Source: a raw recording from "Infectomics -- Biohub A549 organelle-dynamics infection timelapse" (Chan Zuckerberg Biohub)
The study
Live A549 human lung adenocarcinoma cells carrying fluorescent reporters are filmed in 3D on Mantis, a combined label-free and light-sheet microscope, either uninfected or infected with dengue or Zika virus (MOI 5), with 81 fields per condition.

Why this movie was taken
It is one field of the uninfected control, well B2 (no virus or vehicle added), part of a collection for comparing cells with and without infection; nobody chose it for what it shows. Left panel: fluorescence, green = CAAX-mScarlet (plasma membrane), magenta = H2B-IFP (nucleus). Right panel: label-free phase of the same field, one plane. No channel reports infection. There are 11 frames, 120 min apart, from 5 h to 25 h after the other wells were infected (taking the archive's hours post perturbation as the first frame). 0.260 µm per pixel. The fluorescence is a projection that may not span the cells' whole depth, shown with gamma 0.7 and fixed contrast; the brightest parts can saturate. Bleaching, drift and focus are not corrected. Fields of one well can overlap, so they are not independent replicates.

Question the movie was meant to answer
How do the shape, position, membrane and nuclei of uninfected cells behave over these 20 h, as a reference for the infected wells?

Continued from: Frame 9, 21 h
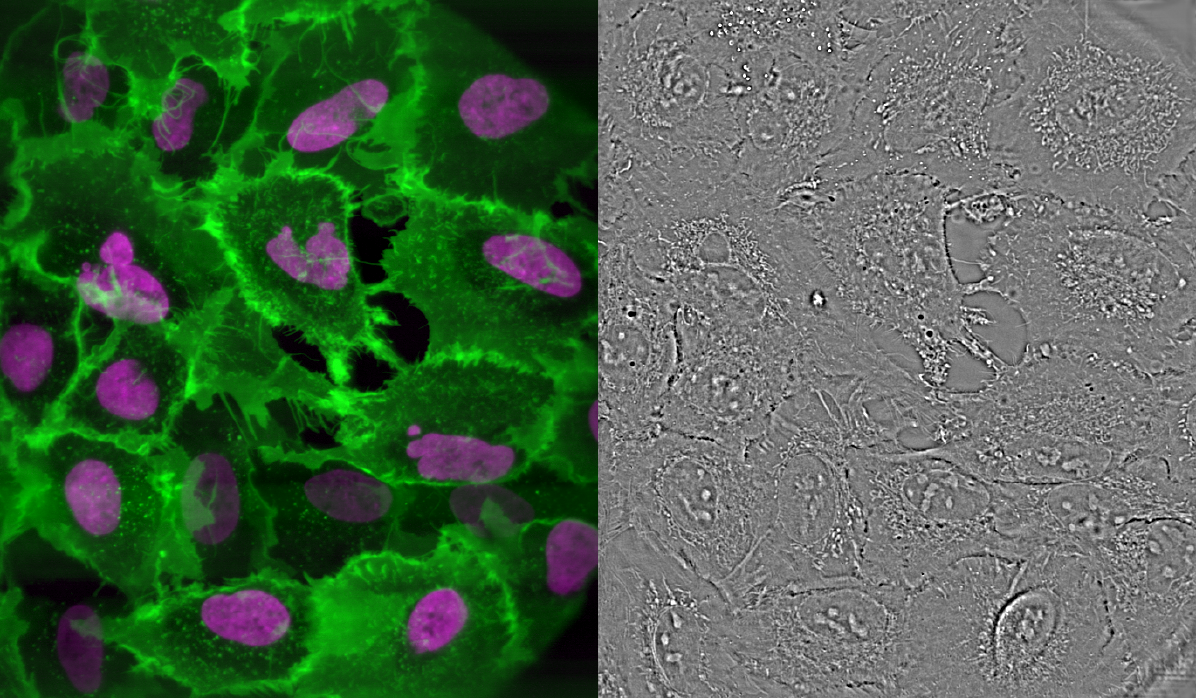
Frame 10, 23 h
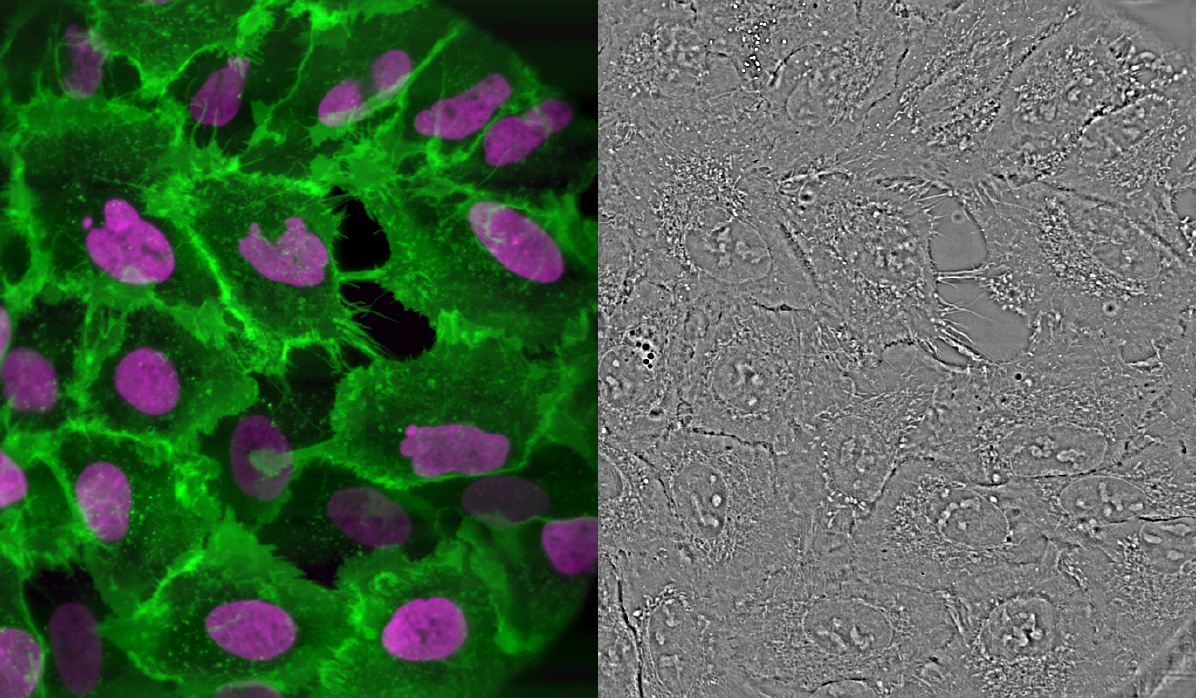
The cell at the upper right has probably divided between frames. Where one broad cell with a single oval nucleus lay, two interphase nuclei of similar H2B level now sit side by side, and phase shows a boundary between them. An overlapping field that covers the far side of this cell still shows all its former neighbours in place, so a cell moving in is unlikely. To their left, an elongated nucleus is crossed by a dim band, but H2B signal continues through it, so this is one nucleus, constricted or partly outside the imaged depth, rather than two daughters.

The notched-nucleus cell has re-spread on one side only. The opening at its lower left has closed, but the gaps facing its right side have merged into two larger ones, keeping the open area near 400 µm². Its margin there, smooth at 21 h, is now fringed with fibres, some bridging to the neighbour. Its nucleus remains U-shaped.

The budded nucleus has filled out, its bud broadly attached. A tiny H2B-positive body beside it now looks separate, possibly a micronucleus. The indented nucleus below has become a smooth oval. At the lower right, the thickened cell has flattened with its nucleoli intact, so it shows no sign of having entered mitosis. In a cell at the left edge, a group of round, phase-dark bodies 1–2 µm across has gathered beside the nucleus where only a couple lay at 21 h, probably vacuoles or lipid droplets.

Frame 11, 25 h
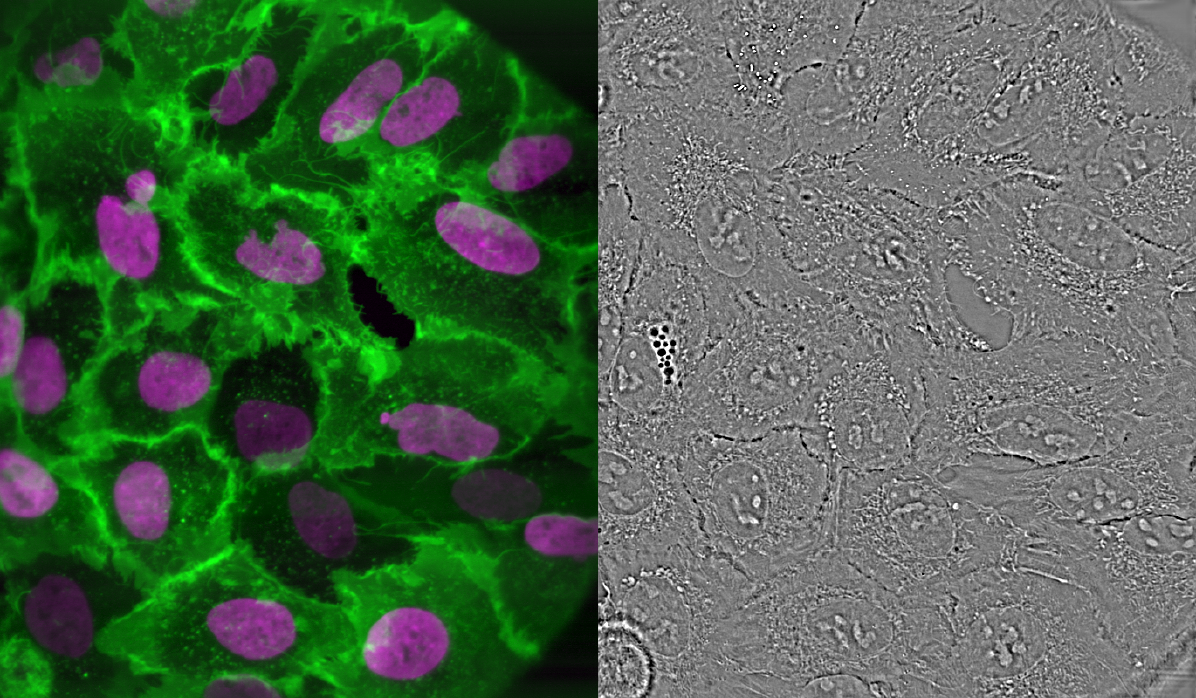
The notched-nucleus cell and its neighbours are sealing the central gaps: the upper hole is down to a pore, the lower one is a narrow slit, and the opening below has filled, so the open area has fallen from about 430 to 150 µm² in 2 h. Continuous membrane has replaced many of the spanning fibres, so spreading probably followed these contacts. The cell's nucleus remains notched although the cell has broadened, so its shape outlasts the contraction.

At the top, the elongated nucleus has lost its dim band and is evenly filled from end to end, confirming a single nucleus. The likely daughters beside it have moved apart. The bud at the left is rounded on a narrow neck again, the tiny body near it is no longer resolved as separate, and the lower malformed nucleus keeps its small bleb. In the cell at the left edge, the phase-dark bodies have increased to more than ten in a tight cluster beside the nucleus, so they are accumulating over hours.

At the lower-left edge, a cell has rounded and phase shows a thick rim. Mitosis is possible, but almost no H2B of this cell lies within the projection, so death is not excluded. Uninfected cells therefore provide a baseline of division, gap remodelling and both persistent and reversible nuclear irregularity.

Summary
A549 cells keep a loose sheet by crawling, spreading along contacts and dividing. At 5 h the sheet is incomplete. The tailed free-edge cell starts back toward its anchored tip by 9 h, moves about 26 µm along the broadening process by 11 h, and by 13 h has joined the isolated cell. Gaps elsewhere open, shrink and reopen: the opening beside the notched-nucleus cell falls from about 850 µm² at 13 h to 300 at 15 h, gaps around this cell reach about 400 µm² when it contracts at 21 h and are no smaller at 23 h, and only a pore and a slit (about 150 µm²) remain at 25 h. Spreading probably follows retraction fibres and tethers that preserve contact.

Three divisions are well supported: prophase at 11 h gives interphase daughters by 13 h, a rounded cell with condensed chromosomes at 17 h gives daughters by 19 h (completed by an overlapping field), and prometaphase at 19 h gives daughters by 21 h. Others are probable at 5–7 h and 21–23 h, and cells rounded at the lower field edge at 9 h were probably also mitotic. Most nuclei remain smooth ovals. The two malformed nuclei stay uncondensed and irregular for 20 h, and a third repeatedly reshapes a bud. A rounded cell at 25 h is unresolved: mitosis or death.

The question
This movie answers partly. Without virus, cells move, contract, re-spread and close gaps (9–15, 21–25 h), divide and flatten within 2 h (11–13, 17–19, 19–21 h), and form filopodia, retraction fibres and CAAX puncta. Lobed, notched and budded nuclei also occur (5, 15, 21, 25 h), so neither rounding, gaps nor nuclear deformity alone would indicate infection. No clear death is seen in this field, though the rounded cell at 25 h is open.

One field gives no reliable rates. The 2 h interval misses most mitotic steps and weakens cell tracking. The typical H2B level drops by about a third from 5 to 7 h and by more than half by 25 h, consistent with bleaching, and incomplete depth coverage truncates some nuclei (15 h) or draws a dim band across one (23 h), so H2B intensity and some nuclear outlines are unreliable.

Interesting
1. Buds and notches face perinuclear CAAX puncta or tubules (11, 15, 19 h). Pulling or indentation near the centrosome, or local lamina weakness, could cause this. A tiny H2B body lay apart from the budded nucleus at 23 h; in another human cancer line, interphase nuclear budding can release micronuclei (PMC3206950), but release was not shown here. The association is fairly clear, the cause uncertain. Test with lamin, centrosome and Golgi markers in full-depth imaging, with dynein or myosin inhibition.

2. Long CAAX filaments loop over both daughter nuclei at 21 h, and fine filaments lie near the likely upper-right daughters at 25 h. Similar filaments cross nuclei of non-dividing cells at 5, 7 and 19 h, and many are rooted in contact zones with neighbours. They could be neighbours' protrusions, dorsal folds or retraction fibres overrun during re-spreading. Confidence is low for both a link to division and their origin. Test with minute-scale 3D imaging of membrane and actin, with neighbouring cells in different labels.

3. One cell at the left accumulates round, phase-dark bodies 1–2 µm across beside its nucleus: a couple at 21 h, a group at 23 h, and more than ten in a tight cluster at 25 h. Comparably large clusters were not found in three other fields of this well. Nucleoli appear bright here, so these may be low-index vacuoles, but focus could make lipid droplets look dark. The accumulation is clear, the identity uncertain. Test with BODIPY, LysoTracker and dextran uptake; uninfected frequency would matter for scoring vacuoles or droplets in infected wells.

